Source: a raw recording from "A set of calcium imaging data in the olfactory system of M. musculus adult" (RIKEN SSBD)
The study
In vivo two-photon GCaMP imaging of the adult mouse olfactory system (sensory neuron cell bodies, their axon terminals in glomeruli, mitral/tufted cells), comparing activity during nasal airflow and during odors at several dilutions.

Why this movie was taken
It is one trial of a series in olfactory bulb glomeruli; the signal is inferred to be from mitral/tufted cell dendrites. The stimulus here is an increase in nasal airflow (rates unknown); another trial in the series used benzaldehyde. Artificial sniffing is inferred at one cycle per 0.6 s. GCaMP variant and genotype are not given. Both panels show the same 445 x 24 µm strip (0.66 µm per pixel, enlarged 3x). Top: gray fluorescence. Bottom: dF/F against the mean of 36-41 s; black no change, red +30%, yellow +80%, white +150% or more, blue -25%, cyan -50%. The 262 frames, 0.107 s apart, cover 36.0-63.9 s of a 70 s recording. Stimulus times were not recorded; onset near 43 s is inferred from sampled trials of the series, and the end is unknown. Each frame averages 3 scans, so a sniff spans about 6 frames. The dF/F is blurred (4 µm), detector offset is not subtracted, and motion and bleaching are uncorrected. The trial was not chosen for its content and may be uneventful.

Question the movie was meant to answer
Does glomerular calcium signal change when nasal airflow is increased, and if so where, when and in which direction?

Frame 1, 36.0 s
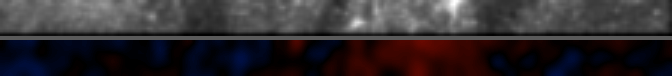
The strip crosses several glomeruli of the olfactory bulb, where sensory axons sharing one odorant receptor excite the apical dendritic tufts of mitral and tufted cells. GCaMP, probably in those tufts, reports calcium entering through glutamate receptors and voltage-gated channels, so it follows synaptic drive and spiking with some lag. Periglomerular and short-axon cells, unlabelled here as far as we know, can restrain both the axon terminals and the tufts. In other work, many olfactory sensory neurons also respond to the mechanical force of airflow, so glomeruli can be paced by sniffing without added odor. Raising the flow asks whether that drive excites particular glomeruli, or recruits enough inhibition to lower calcium in others.

The tufts are now in their resting state under ongoing artificial sniffing, before the inferred onset. Bright neuropil patches are separated by dimmer gaps, probably glomerular borders or vessels. The brightest, roughly 90 µm across and so about one glomerulus wide, sits modestly above its own baseline mean almost throughout, while its neighbours are near or slightly below theirs. That coherence suggests shared input to one glomerulus, perhaps one phase of a sniff or a spontaneous burst; a single frame cannot separate these from slow drift or tissue movement.

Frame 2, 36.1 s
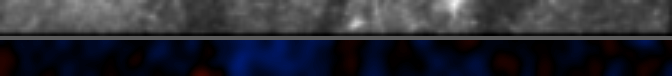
The tufts are still at rest under baseline sniffing, and calcium is falling in two adjoining glomeruli, probably as drive wanes late in a sniff. Within 0.1 s the brightest glomerulus drops from about 7% above its mean to near it. The adjoining neuropil, about 70 µm wide and so perhaps another glomerulus, dips about 7% below its own mean, while the rest of the strip stays close to baseline.

A partial fall of this size is compatible with the tail of a sniff-locked transient if the GCaMP is fast, whereas slow drift cannot explain it. In other work, sensory axon terminals and mitral/tufted cells lock to the sniff without added odor [PMC7378796]. Scan noise should largely average out over a whole glomerulus, and the tissue shifts sideways by less than 0.1 µm here, so neither is a good explanation; a small axial movement is not excluded. The neighbour's dip is too small and brief to call inhibition. Only recurrence about every six frames would establish sniff pacing.

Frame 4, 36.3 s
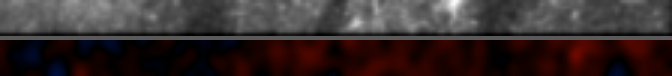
Several glomeruli have risen together to about 5% above their baseline means, consistent with a weak wave of synaptic drive reaching their tufts under ongoing sniffing. The rise is staggered: at 36.2 s the neighbour is already recovering from its dip, and the neuropil beyond the brightest glomerulus's far border edges up with it, while the brightest glomerulus is still slightly below its mean. It joins about 0.1 s later. The glomerular neuropil on the opposite side stays near baseline, so the change is not uniform across the strip.

In other work, glomeruli respond at different phases of a sniff, and GCaMP can rise this quickly, so a sniff-locked transient with unequal latencies is plausible. Axial tissue displacement could also produce a small, regional rise. The brightest glomerulus was elevated and falling about 0.3 s earlier and is climbing now, which could be opposite phases of one 0.6 s cycle, but less than a full cycle cannot prove pacing. The neighbour's quick recovery makes inhibition a poor explanation for its dip. This precedes the inferred flow increase, so it counts as resting fluctuation.

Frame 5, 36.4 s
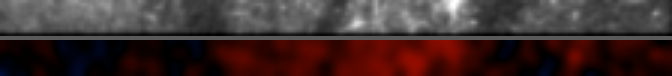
The tufts of the brightest glomerulus are gaining calcium, probably as synaptic drive builds during one sniff. Their signal has climbed over two successive frames to about +13%, and the fluorescence itself is brighter. The adjoining neuropil that had dipped rises too, more weakly, to about +8%, while the glomerular neuropil on its other side stays near baseline. Beyond the brightest glomerulus's far border, the small rise is patchy and has stopped growing.

The rise stops near the dim gaps that probably mark glomerular borders, and the regions do not grow in step. This favours separate inputs with different sniff phases over uniform scan noise, although tissue movement locked to nasal pressure could still shift brightness unevenly. The two glomeruli have now passed from a fall to a rise, as one turn of a sniff-paced cycle would require, but only a repeat at about 0.6 s would confirm it. This still precedes the inferred flow increase, so it belongs to the resting rhythm.

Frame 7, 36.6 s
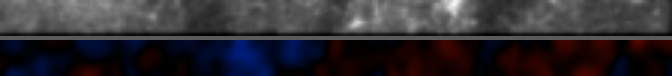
The glomerular tufts are coming down from their small rise, probably as drive wanes late in a sniff, and they do so in sequence. The neighbour peaked at 36.4 s and is back near its mean by 36.5 s, while the brightest glomerulus stays elevated. By 36.6 s that glomerulus is only slightly above its mean and the neighbour has fallen about 6% below its own, by up to 10% toward its outer side. The neuropil beyond the far border remains weakly positive.

The same pairing, with the brightest glomerulus dropping as the neighbour dips, occurred at 36.1 s, about five frames earlier. At this sampling, that roughly fits the 0.6 s cycle and modestly supports sniff pacing. The neighbour loses about 14% of its baseline signal in 0.2 s, which requires a fast GCaMP, so axial movement locked to nasal pressure competes with calcium clearance. The dip is more likely a trough of this resting rhythm than proof of inhibition.

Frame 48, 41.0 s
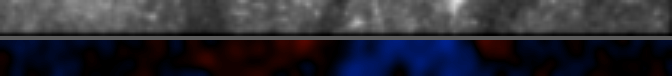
The glomerular tufts are still in their resting rhythm, and the neighbour shows no sustained gain or loss of calcium in the 4.4 s since 36.6 s. The brightest glomerulus drifts slowly down: its sniff peaks have slipped from about +13% to +6% and its troughs from about -3% to between -8% and -10%. It now sits about 8% below its mean in one of those troughs: it was about 10% low at 40.4 s, rose to +5% at 40.6-40.7 s, and fell back by 40.9 s. That 0.6 s return matches the inferred artificial sniff and recurs through the rest period, so pacing is now well supported.

The adjoining neighbour is already slightly positive, because it leads by about 0.07 s in every cycle so far. Sensory input arriving at different sniff phases could produce this lag, and it makes inhibition unnecessary to explain the neighbour's dips. The neuropil on the neighbour's other side also swings weakly. Throughout each glomerulus the fluorescence rises and falls together rather than in opposite directions across its bright edges, which argues against sideways movement; axial movement remains possible. The slow decline is nearly confined to one glomerulus, so it is not uniform bleaching; weakening drive or slow focus drift could cause it. These swings set the size that any airflow response must outlast or exceed.

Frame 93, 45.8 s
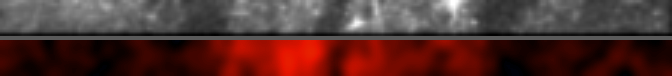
Two neighbouring glomeruli have taken up much more calcium in their tufts, probably because stronger airflow drives their sensory axons harder. The neighbour rises first, at about 43.4 s, and the brightest glomerulus about 0.1 s later, each at the start of its usual sniff phase. Over the first two sniffs they peak near +64% and +53% (44.1-44.3 s), then decline, so by 45.2-45.8 s the neighbour swings between about +17% and +39% and the brightest glomerulus between +15% and +37%. Their troughs still exceed the resting peaks: calcium probably enters faster than it clears between sniffs, leaving a plateau beneath each transient.

The outer neuropil on both sides is recruited too, more weakly and briefly, reaching +17-22% in the first sniffs and about +5-10% or less by 45.8 s. The response is thus a broad, weak rise with strong excitation of two glomeruli. The neighbour still leads by about 0.1 s, and processes brighten in place, making sideways movement a poor explanation.

This fits mechanosensitive input, known from other work [PMC8007577], but faster delivery of trace odor could do the same. In the series' benzaldehyde trial of this field, odor strongly drives the outer neuropil and lowers the brightest glomerulus, so traces of that odor would not produce this pattern. No glomerulus shows sustained suppression here. The link to airflow rests on the inferred 43 s onset.

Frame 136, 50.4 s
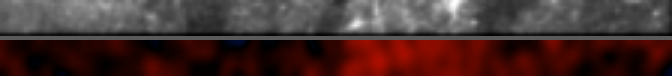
The airflow-period plateau has largely drained from both glomeruli by now, and unequally. The neighbour, which swung between about +17% and +39%, now stays between near baseline and about +12%. The brightest glomerulus still carries a strong transient each sniff, from about its mean at 49.9-50.0 s to about +23% at 50.3 s. Its trough remains above the resting trough of about -10%, so some extra calcium persists. The neuropil beyond its far border was re-excited on two successive sniffs, to +15-20% near 46.8 and 47.3 s, before fading.

Sustained drive to the tufts has probably weakened, so calcium clears more fully between sniffs, while the brightest glomerulus's phasic swing is about 40% larger than at rest. Either the airflow step has ended, or it continues and the response has adapted through sensory transduction, terminal release or local inhibition. Adaptation is likelier: sniff transients remain enlarged, and in the benzaldehyde trial of the same field odor-driven glomeruli are still strongly active at this time. The neighbour's larger loss could reflect faster adaptation. Its weak peak near 50.2 s still leads the brightest glomerulus by about 0.1 s, so the phase order survives. Neither glomerulus has dipped below its resting range.

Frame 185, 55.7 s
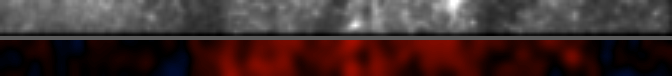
The tufts have settled into a steady sniff-paced state, with no second plateau and little further net loss of calcium since 50.4 s. Over one sniff the brightest glomerulus falls from about +20% at 55.1 s to its mean at 55.5 s, then regains about half of its climb within 0.2 s. Across sniffs its rise and fall each take about 0.3 s, so the transient is nearly symmetric and gives no sign that slow clearance shapes it. The neighbour swings between about +5% and +15%, bottoming near 55.3 s and recovering first, so its lead survives.

Both glomeruli still run roughly 10% above their resting range, and the brightest one's swing remains about a third larger than at rest, which points to drive that is still enhanced. An offset this long-lived is unlikely to be leftover calcium from the plateau; weak continuing drive is the simplest reading, slow focus drift could contribute, and bleaching would lower it. The neighbour, after sinking to about +4% near 51 s, climbed back to about +13% by 54 s, so its earlier loss was partly reversible and does not show steadily faster adaptation. The outer neuropil's dips are brief and small, so they do not show sustained suppression.

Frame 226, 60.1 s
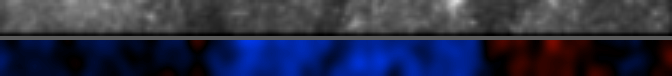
The tufts of both responsive glomeruli have lost calcium abruptly and settled into a low state, probably because the flow step ended near 55.7 s and left sniff-paced drive weaker than at rest. From 55.8 s the brightest glomerulus falls to -9% by 56.0 s, manages only about -5% where a peak was due, and reaches -15% by 56.7 s; the neighbour pauses near baseline for one sniff, then falls to about -17% by 57.1 s. Both have since averaged about -12%, mostly between -8% and -18%, so even their peaks lie near the old resting troughs. The rhythm is about 40% shallower but keeps its order: the neighbour bottoms near 59.5 s and the brightest glomerulus about 0.1 s later.

The loss stops at the borders of the pair: adjacent neuropil beyond the far border is slightly above baseline at 60.1 s, the outer ends are only a few percent below, and landmark processes stay in place. In the benzaldehyde trial of this field, odor-driven glomeruli switch off at the same time while the brightest glomerulus, lowered by odor, rises above baseline. A shared stimulus offset is therefore likely, and bleaching or gross movement is not, although a local focus change tied to nasal pressure is not excluded.

Adapted sensory neurons, depressed release or lingering inhibition could hold the drive low. In other work, 30 s of odor reduced glomerular responses for minutes, mainly through adaptation in the periphery [PMC4585128]. Without recorded stimulus times, a true off-response remains unproven.

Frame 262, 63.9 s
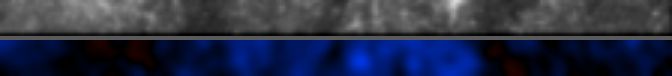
The paired glomeruli are still in the low-calcium state, and sniff-paced drive shows no clear recovery. The tufts of the brightest glomerulus climb from about -17% at 63.2 s to -5% at 63.5 s, then sink back to -16% by 63.8 s. That single peak is higher than the -8% to -10% of most sniffs since 60.1 s, but its mean over the last two seconds, about -13%, has barely changed. The neighbour moves less, mostly between -7% and -15%, with a mean near -12%. Its lead has narrowed to a small fraction of a frame in some of the last sniffs, though it still bottoms about 0.1 s earlier at 63.7 s.

Seconds of steady undershoot outlast ordinary GCaMP clearance, so reduced input is plausible: adapted sensory neurons, depressed release or lingering presynaptic inhibition. The low level holds flat rather than sinking, which does not look like progressive bleaching, though a maintained focus change remains possible. The neuropil beyond the far border has slipped back to around baseline, so only its slight rise at 60.1 s was transient; the contrast with the low pair persists.

Overall, the movie shows a strong rise in two glomeruli, over a weak and brief rise around them, after the inferred airflow onset, then a late fall below baseline whose link to flow offset is likely but unproven.

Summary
Sensory axons carry each sniff's drive into glomeruli, where mitral and tufted cell dendrites, the inferred source of the GCaMP signal, take up calcium. At rest (36.0-43.3 s) two adjoining glomeruli rose and fell every 0.60 s, the neighbour leading the brightest by about 0.07 s, while the brightest slowly lost about 1% per second. The neighbour rose abruptly at 43.4 s and the brightest about 0.1 s later; they peaked near +64% and +53% at 44.1-44.3 s. The outer neuropil rose briefly to about +20%. Over 4-5 s the pair declined to a sniff-paced state about 10% above rest, with enlarged transients in the brightest, lasting to 55.7 s. From 55.8 s both fell within about 1.3 s below their resting range and stayed at about -13% on average until 63.9 s, with shallower sniff swings and no clear recovery. The raised state thus lasted about 12 s. Driven glomeruli in the benzaldehyde trial of the same field switch on and off at nearly the same times, so the stimulus probably spanned this period and the early decline is adaptation.

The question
Largely answered for this trial, though stimulus times were not recorded. Glomerular calcium rises at 43.4-43.5 s, strongly in two neighbouring glomeruli and weakly and briefly in the neuropil around them. A smaller elevation persists in the pair to 55.7 s, then reverses at the likely offset into an undershoot largely confined to them. No glomerulus shows sustained suppression during the raised period. The pattern differs from benzaldehyde, which strongly drives the outer neuropil and lowers the brightest glomerulus, so traces of that odor are an unlikely cause. Mechanical drive, other trace odors and a pressure-induced focus shift remain unseparated.

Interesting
1. The undershoot lasts at least 8 s, and sniff swings shrink by about 40%. It could reflect adapted sensory neurons, depressed release or lingering inhibition; in other work, habituation after 30 s of odor was mainly peripheral [PMC4585128]. Excitation alone may not explain it: in the benzaldehyde trial the strongly driven outer neuropil shows little undershoot, while the brightest glomerulus, lowered by odor, overshoots. I am confident of the drop, but not of its cause. Recorded flow times, a calcium-insensitive second fluorophore, axon-terminal imaging and GABA-B block would separate these.

2. The plateau fades within 4-5 s while the brightest glomerulus's sniff transients stay about a third larger than at rest. Sustained and phasic drive may adapt differently, perhaps through transduction or presynaptic inhibition. Confidence is moderate, since GCaMP nonlinearity or saturation could distort the comparison. Flow steps of several sizes, with glutamate and calcium imaging in the same glomeruli, would test it.

3. The neighbour leads by about 0.07-0.08 s at rest and when raised, and by a similar but less steady amount in the low state. The glomeruli may receive receptor inputs with different latencies, or air may reach their epithelial zones at different times. The lag is below one frame but repeats in every sniff at rest, and the rhythm's spatial pattern does not fit sideways movement, so confidence is fairly high for the lag and low for its cause. Faster scanning, changed sniff rates and reversed flow would test it.

